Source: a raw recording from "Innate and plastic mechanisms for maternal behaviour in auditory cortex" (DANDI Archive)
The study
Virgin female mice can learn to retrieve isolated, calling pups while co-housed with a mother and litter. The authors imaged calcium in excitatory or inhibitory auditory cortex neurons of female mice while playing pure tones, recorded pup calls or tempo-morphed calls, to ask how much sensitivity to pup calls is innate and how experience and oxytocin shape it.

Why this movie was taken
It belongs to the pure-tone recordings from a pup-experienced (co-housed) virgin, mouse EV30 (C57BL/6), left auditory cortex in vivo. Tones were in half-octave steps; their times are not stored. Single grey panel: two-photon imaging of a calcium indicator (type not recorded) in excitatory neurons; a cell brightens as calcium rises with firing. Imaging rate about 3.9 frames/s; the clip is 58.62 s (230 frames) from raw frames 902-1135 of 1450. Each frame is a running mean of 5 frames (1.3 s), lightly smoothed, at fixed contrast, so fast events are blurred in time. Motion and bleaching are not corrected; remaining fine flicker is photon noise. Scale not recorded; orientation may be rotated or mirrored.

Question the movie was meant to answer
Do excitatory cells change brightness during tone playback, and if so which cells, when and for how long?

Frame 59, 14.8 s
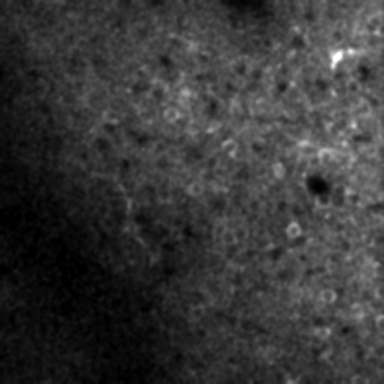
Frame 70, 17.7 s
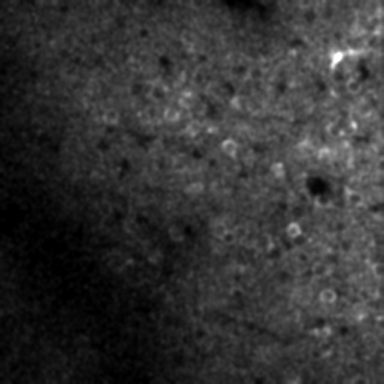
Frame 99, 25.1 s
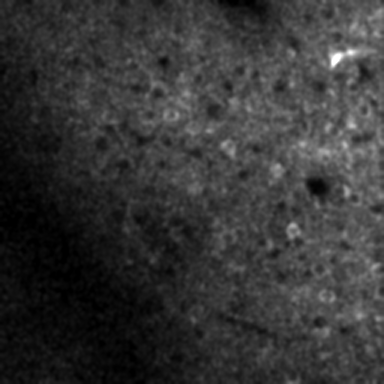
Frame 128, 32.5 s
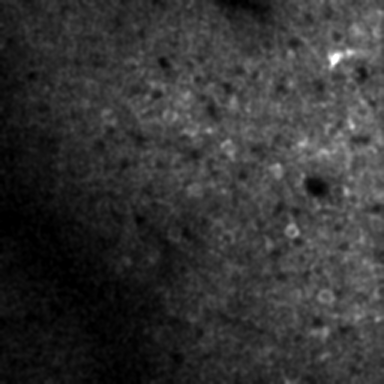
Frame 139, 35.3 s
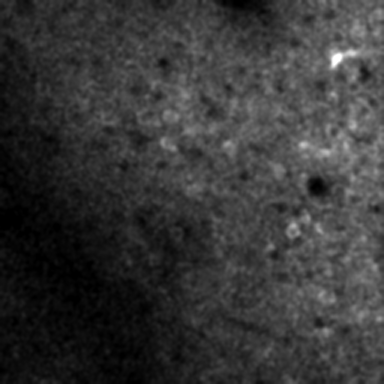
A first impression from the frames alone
Population calcium recurs at about 5.1 s, with several skipped beats. Seen and measured in the notes: neuropil rises lie near 9.5, 20, 25, 36, 40.4 and 45.8 s, and soma flashes near 10.5, 20.2, 35.6, 40.7 and 45.8 s. The first-frame brightness of the round neuron also falls on this beat. Beats near 5, 30.5, 50.9 and 56 s have no clear somatic flash. Inference: regularly spaced tones drive the population, and the skipped beats could be tones outside these cells' preferred range or failures of sparse cortex. If so, the missing tone times could be recovered from the imaging itself. Off-beat rises (28 and 12.3 s, and the pair near 39.5 and 47 s) limit confidence.

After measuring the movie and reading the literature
Brain flashes hint at hidden tone schedule
In a mouse hearing tones, auditory cortex brightened at six of eleven moments on a five-second grid, but off-beat events and the one-minute clip mean that neither a regular rhythm nor a link to the tones is established.

The main test that this claim needs, folding the full recording at known sound times, cannot be run: only 230 of 1450 frames and no sound times are available. The tests that could be run do not establish a rhythm in this movie. A search over periods gives p=0.32 for neuropil and p=0.48 for soma onsets. The fixed 20-frame period (5.12 s) gives p=0.033, which weakens to 0.18 once two movement epochs are removed. Planted pulses with as many skipped beats were found in only 5% of searches and 28% of fixed-period tests, so these failures do not exclude a rhythm either.

What is seen is sound. The cortex brightens in discrete waves near 9.5, 20, 25, 28, 36, 40.4 and 45.8 s. Six of eleven windows on the 20-frame grid rise by 3-11%, against none to three at most other offsets. Two of five picked structures keep to the grid within about a frame: the round cell on the left and the cell that flashes at 20 s. Three have off-beat onsets. The five on-beat times alone look striking (p=0.0004), but all eight soma times do not (p=0.74).

The best support is from another mouse. The phase found here predicts the neuropil rises of EV42, under the same tone protocol, at p=0.0135. That is one of five movies, about 0.07 after correction. It holds when movement is removed from the main movie, but is lost at the main movie's own best period, 20.5 frames (p=0.12), and EV42's somata do not follow it. The three tone movies together favour about 15 frames.

Movement is a confound at two beats, with displacements of 2-3 pixels. The rises at 20, 36 and 40 s lack it and include single bright cells. The five-frame running mean blurs onsets but does not create this alignment from noise (0.1% of runs); a short excerpt of irregular real events could.

I therefore put regularly timed sound, mixed with other activity, at 0.45 and irregular spontaneous events at 0.40. Sound as the cause, and tuning or failure as the reason for skipped beats, remain untested. The nearest paper opened, PMC12685297, already describes sparse and variable sound responses in mouse auditory cortex. Only a possible trial clock for EV30 and EV42 would be new, and the unread Methods may state it.

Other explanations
1) Irregular spontaneous population events with the beat partly seen by selection: about 0.40. For: scan p=0.32; eight soma times p=0.74; several onsets 13 frames apart. Against: EV42 phase match, uncorrected p=0.0135.
2) Movement, focus or arousal as the main cause: about 0.10. For: the 8-14 s rise accompanies a 3-pixel displacement and blurring, the 45.8 s rise a 2-pixel jump; speed-slope correlation 0.37; fixed-period p weakens to 0.18 without them. Against: 20, 36 and 40.4 s have no displacement and include local cell flashes.
3) Sounds at another interval, for example 15 or 19.5 frames: about 0.04, poorly constrained.
4) Processing or acquisition artefact: about 0.01. The 5-frame mean blurs onsets by about 1.3 s but noise passed through it reaches the observed 20-frame strength in only 0.1% of runs. This control rules out smoothed noise, not irregular real events. The 230-frame excerpt, about 11 cycles, can make a chance alignment look regular. Fixed contrast cannot time events.

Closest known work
Nearest opened: PMC12685297 (passages), mouse auditory cortex two-photon imaging; says repeats of one sound activate differing sparse ensembles with high trial-to-trial variability. Same: a possible cause of skipped beats. Differs: sounds are known. PMC5758803 (passages): rhythmic tones at 2 s drive layer 2/3 cells, with echo responses after the train and spontaneous events. Same: regular tones. Differs: known timing, shorter interval. PMC8387235 (passages): maternal-learning study whose mapping tones were at 0.5-1 Hz; not this two-photon protocol. PMC6968873 (search opening only): spontaneous correlated activity in mouse auditory cortex. PMC7728401 (search opening only): separating evoked from spontaneous activity. What is left as new: no biology; at most a possible 20-frame trial clock for these files.

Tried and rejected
Could not be run: folding all 1450 raw frames, comparison with stored sound times, a silent control, the published interval. Run: autocorrelation, no clear 5.1 s peak; strict soma detector, only 13 events in main; first two hand-placed ROI tables missed the cells because the sheet header offset was not removed, replaced by; multi-onset ROI test, negative; equal-raw-frame cross-correlation of EV30 and EV42, r=0.19 at lag 0 and higher at lags 20-30, so no shared tone order shown. File lengths 1450, 1220, 1620 are not all multiples of 20 and were not used as evidence. About ten periodicity tests were made; most p values are uncorrected.

